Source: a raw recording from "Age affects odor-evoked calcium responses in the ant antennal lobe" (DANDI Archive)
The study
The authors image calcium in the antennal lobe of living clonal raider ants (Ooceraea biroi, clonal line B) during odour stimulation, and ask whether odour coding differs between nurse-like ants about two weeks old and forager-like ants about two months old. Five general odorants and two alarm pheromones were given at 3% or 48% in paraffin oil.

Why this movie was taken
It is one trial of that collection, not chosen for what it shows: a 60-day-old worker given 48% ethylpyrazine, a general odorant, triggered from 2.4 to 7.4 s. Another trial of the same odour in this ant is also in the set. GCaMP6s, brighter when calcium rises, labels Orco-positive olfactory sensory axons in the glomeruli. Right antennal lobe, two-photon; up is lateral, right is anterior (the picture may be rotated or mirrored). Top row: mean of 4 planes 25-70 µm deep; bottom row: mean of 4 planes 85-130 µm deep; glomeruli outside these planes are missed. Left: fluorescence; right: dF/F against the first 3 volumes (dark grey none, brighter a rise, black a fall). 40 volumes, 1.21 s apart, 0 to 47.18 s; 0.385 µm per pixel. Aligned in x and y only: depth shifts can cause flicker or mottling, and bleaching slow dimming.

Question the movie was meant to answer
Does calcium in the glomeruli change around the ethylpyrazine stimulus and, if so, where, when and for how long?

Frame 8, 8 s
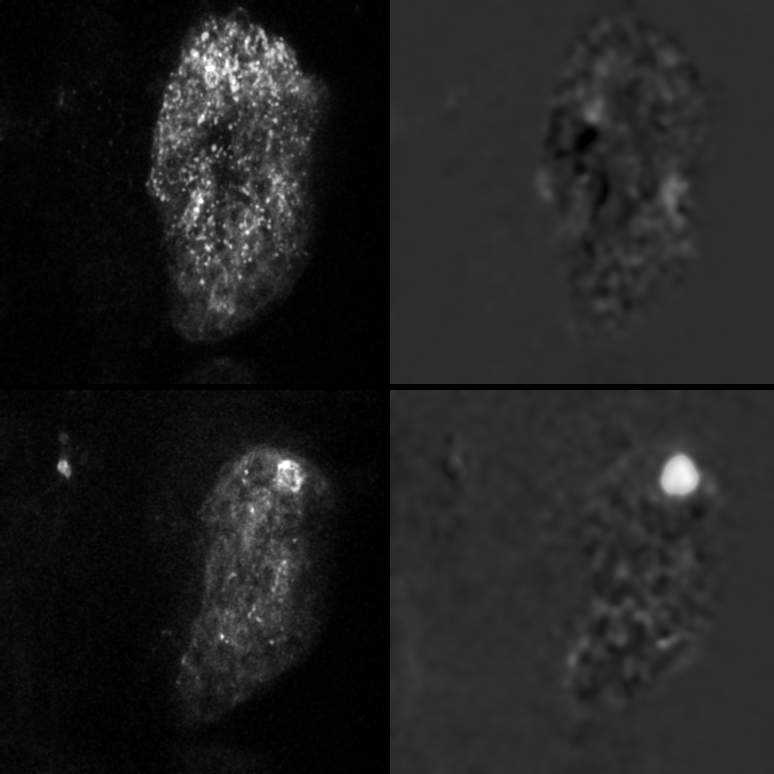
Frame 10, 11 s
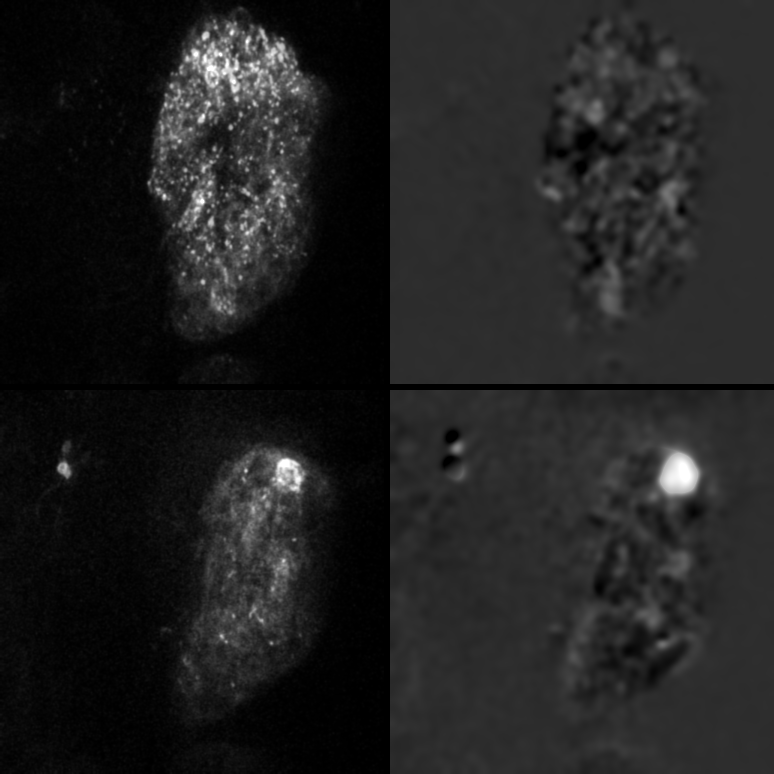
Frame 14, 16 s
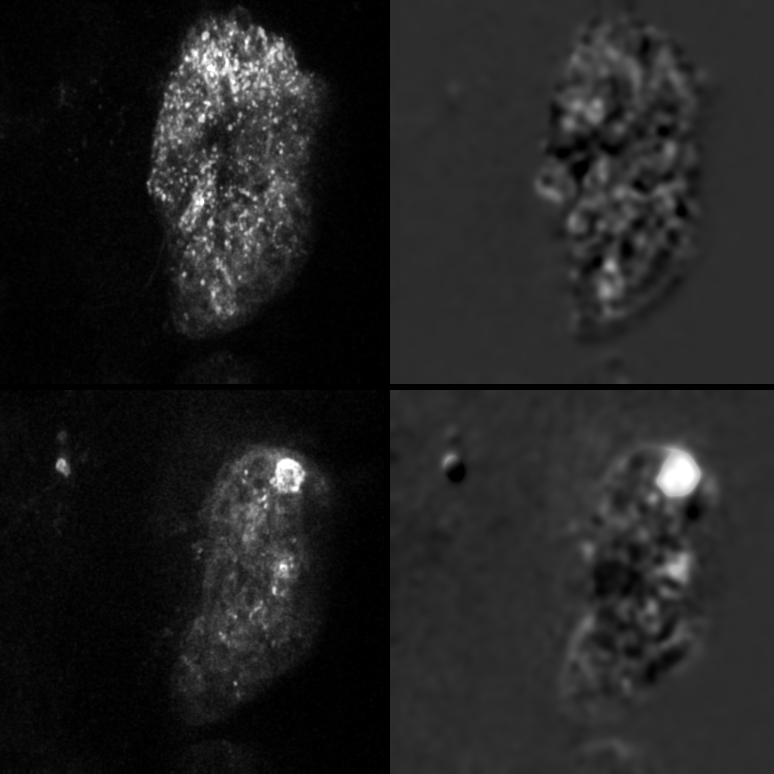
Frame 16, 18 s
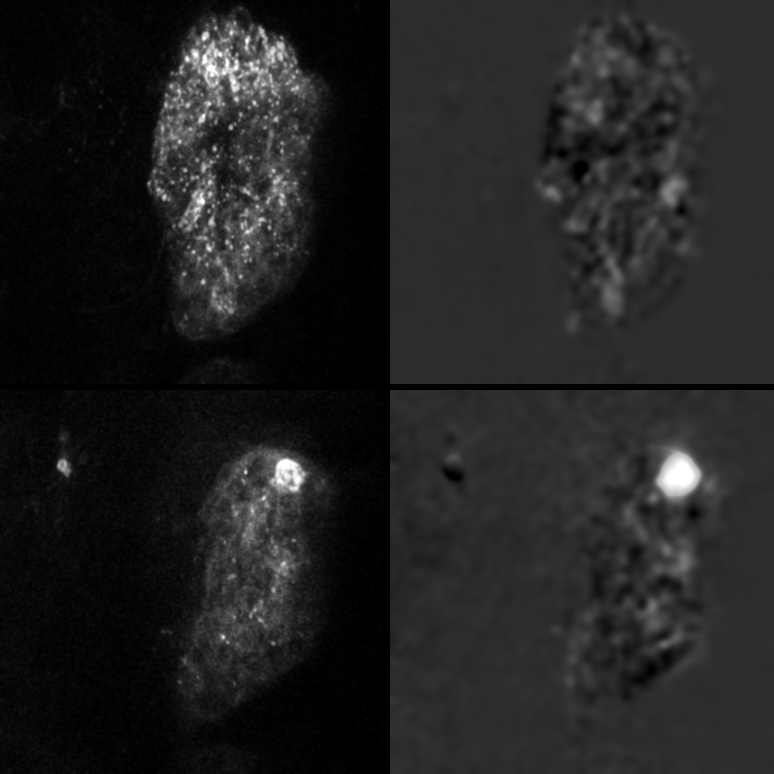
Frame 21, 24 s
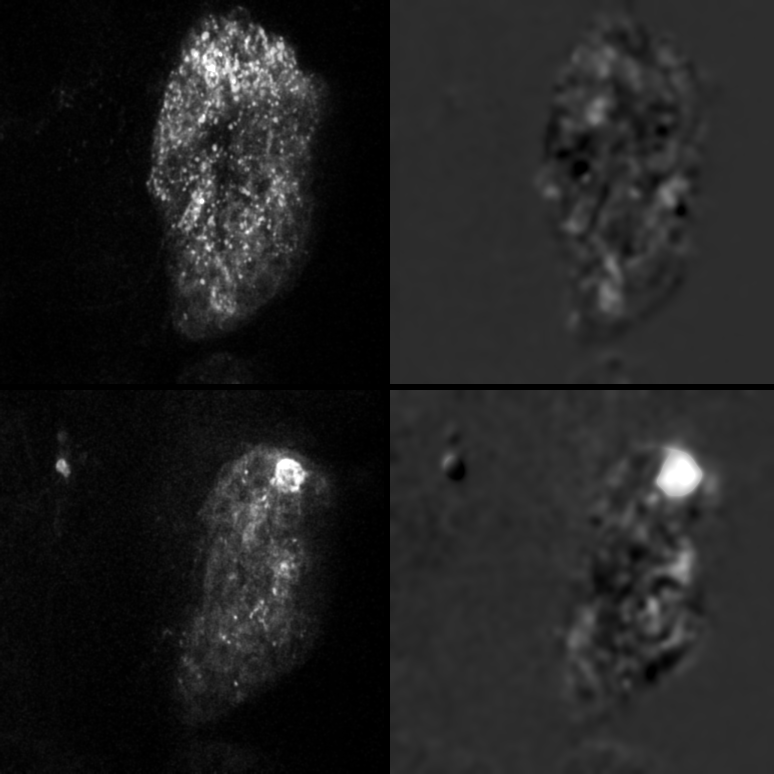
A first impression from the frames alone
Sensory-terminal calcium stays near plateau for about 40 s after a 5 s ethylpyrazine trigger, with no recovery captured. Seen: the glomerulus is clear at 6 s, strong by 8 s, and still near the top of the dF/F range at 47 s. Late easing is only a few per cent, much of it shared with the rest of the deep lobe. The signal survives every bout of tissue movement. Notes report that it recurs in the repeat trial and in other ants, but not with 4-methyl-3-heptanone. Known: GCaMP6s normally decays over seconds, so indicator kinetics alone do not explain this. Inference: lingering vapour, slow odorant clearance in the sensilla, a receptor that stays active, or slow terminal calcium clearance. The lack of visible adaptation is as notable as the duration, although display saturation could hide part of it.

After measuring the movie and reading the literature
Ant smell signal lingers 40 seconds after puff
In four of four trials, from three old ants given a five-second puff of concentrated ethylpyrazine, one smell-processing unit's sensory nerve endings brightened about three- to fourfold and kept roughly three quarters or more of that calcium signal to the end of the 47-second recording, but nobody measured whether the smell itself had left the antenna.

What could not be tested comes first: there is no vapour or spike record and no solvent trial among these movies, and the recording stops before recovery. The cause of the persistence is therefore open.

What is seen is solid. In 4 of 4 trials with 48% ethylpyrazine, from three old ants, one anterolateral deep glomerulus brightens about three- to fourfold and remains bright to 47 s. In the main movie the rise begins about 3 s after the trigger, is half complete at 8.5 s and 90% complete at 13.3 s. Counting only pixels that never clip, the signal after 39 s is 85-90% of its 17-32 s level here, 72-79% in the same ant's repeat, 80-89% and 91-102% in the other two ants. So the first reader's plateau is real, but its easing is more than a few per cent and differs between trials. Display clipping and lobe motion do not explain it. Averaging of four planes may distort its size; it would hardly invent its timing.

Is this glomerulus special? The evidence is mixed. A weaker response to the same puff fell clearly more in 2 of 4 trials; in one the difference depended on normalisation, and in the main trial the weak response did not fall. In the two 4-methyl-3-heptanone movies the ethylpyrazine position showed no sustained rise, but both moved badly. In the same ant another glomerulus responded to 4-methyl-3-heptanone and was still visible at 46 s, though how much remained depends on normalisation. It is neither a clean decaying control nor firm proof of general persistence.

My best guess, about 45%, is slow loss of odorant after a very concentrated puff, masked in a strongly driven channel. The signal climbs for 3.5-7 s after nominal valve closure in 4 of 4 trials, and the Methods read mention no vapour check. Persistent receptor activity (about 20%), slow terminal calcium (15%) and odour simply remaining on (10%) all remain.

The lack of visible adaptation is not itself surprising: fly receptor terminals hold calcium through two minutes of odour. The nearest opened result is the prolonged class of fly receptor-axon responses, most of which end within 20 s. What is left as new is a length of about 40 s in an ant glomerulus, conditional on the odour being gone. The source paper counts ethylpyrazine-responsive glomeruli and reports slow decline only for 3-hexanone in PGb; its supplements and its companion paper could not be seen.

Next test: photoionisation at the antenna during several-minute imaging, with solvent and 3% trials.

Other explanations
1. Persistent receptor activity or slow receptor shut-off after odour has gone. For: one glomerulus selectively long-lasting in 4 of 4 trials; faster fall of a weaker one in 2 of 4. Against: falling odour with saturation gives the same. Missing test: vapour plus spikes. About 20%.

2. Slow terminal calcium clearance or release from stores, without firing. For: a 5 s odour recruits a store-dependent component in fly terminals. Against: nothing here tests it; it would have to last about 40 s. About 15%.

3. Odour valve effectively open throughout. Cannot be excluded: no valve or vapour record seen. A partial fall of weaker responses in 2 of 4 trials is mildly against. About 10%.

4. Indicator kinetics alone. GCaMP6s decays over seconds (established knowledge), so it needs a continuing calcium source; it may compress decay. About 4%.

5. Display clipping. Does not account for the plateau: never-clipped pixels keep 72-102%.

6. Depth drift or plane averaging. Unlikely as cause of the rise (4 of 4 at the stimulus, lobe-divided, moved frames dropped), about 2%. The remaining few per cent is for causes not listed. A structure in rec_16043239 brightening from about 30 s shows that late bright events not locked to the stimulus also occur.

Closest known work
Nearest opened: PMC5960692 (passages), Drosophila ORN axon calcium sorted into on, off and prolonged classes; in most glomeruli positive responses are back to baseline within the 20 s recording; PID and suction used. Same: odour- and glomerulus-specific prolonged calcium in receptor axons. Left as new here: about 40 s near plateau, an ant, ethylpyrazine, and that only if odour had gone.

PMC11265976 (opened): the same dataset; slow decline only for 3-hexanone in PGb. Differs in odour and glomerulus.

PMC6581506 (passages): fly ORN terminal calcium sustained over a 2 min fluctuating odour while firing adapts. Same: no visible adaptation in terminals. Differs: odour present and measured.

PMC3226658 (passages): fly ORN terminals, 5 s odours, store-dependent second component, sustained up to 2 min of odour with a short tail. Differs: tail short, aequorin.

PMC2841603 (passages): Camponotus projection neurons, return over several seconds, some prolonged tonic. Differs: second-order cells, 1 s odour.

From memory only, not found in two searches: ultra-prolonged mosquito CO2-neuron and supersustained fly responses. Leads, not tests.

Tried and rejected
My own earlier claim that the weaker glomerulus falls two to four times faster in three trials: cut to 2 of 4 after rechecking with never-clipped pixels and four normalisations; one trial depends on normalisation and the main trial goes the other way. My claim that a 4-methyl-3-heptanone glomerulus stays at half its peak: now only 'visible but depends on normalisation'; that movie dims about 50%.

Display clipping as the cause of the plateau: rejected. Motion or depth: moved frames dropped and lobe division; plateau remains. Projection and averaging: each panel averages 4 planes 15 um apart and smooths, which can mix neighbouring glomeruli and dilute amplitude, and only one plane may hold the glomerulus; this could alter dF/F and the weak-glomerulus comparison, but is unlikely to create a stimulus-timed plateau in 4 of 4 trials. Single planes were not available. The 3% 4-methyl-3-heptanone movie is too unstable for a decay control. Small peaks in shallow planes looked mostly like motion. Ten searches returned no clonal raider ant ethylpyrazine time course.

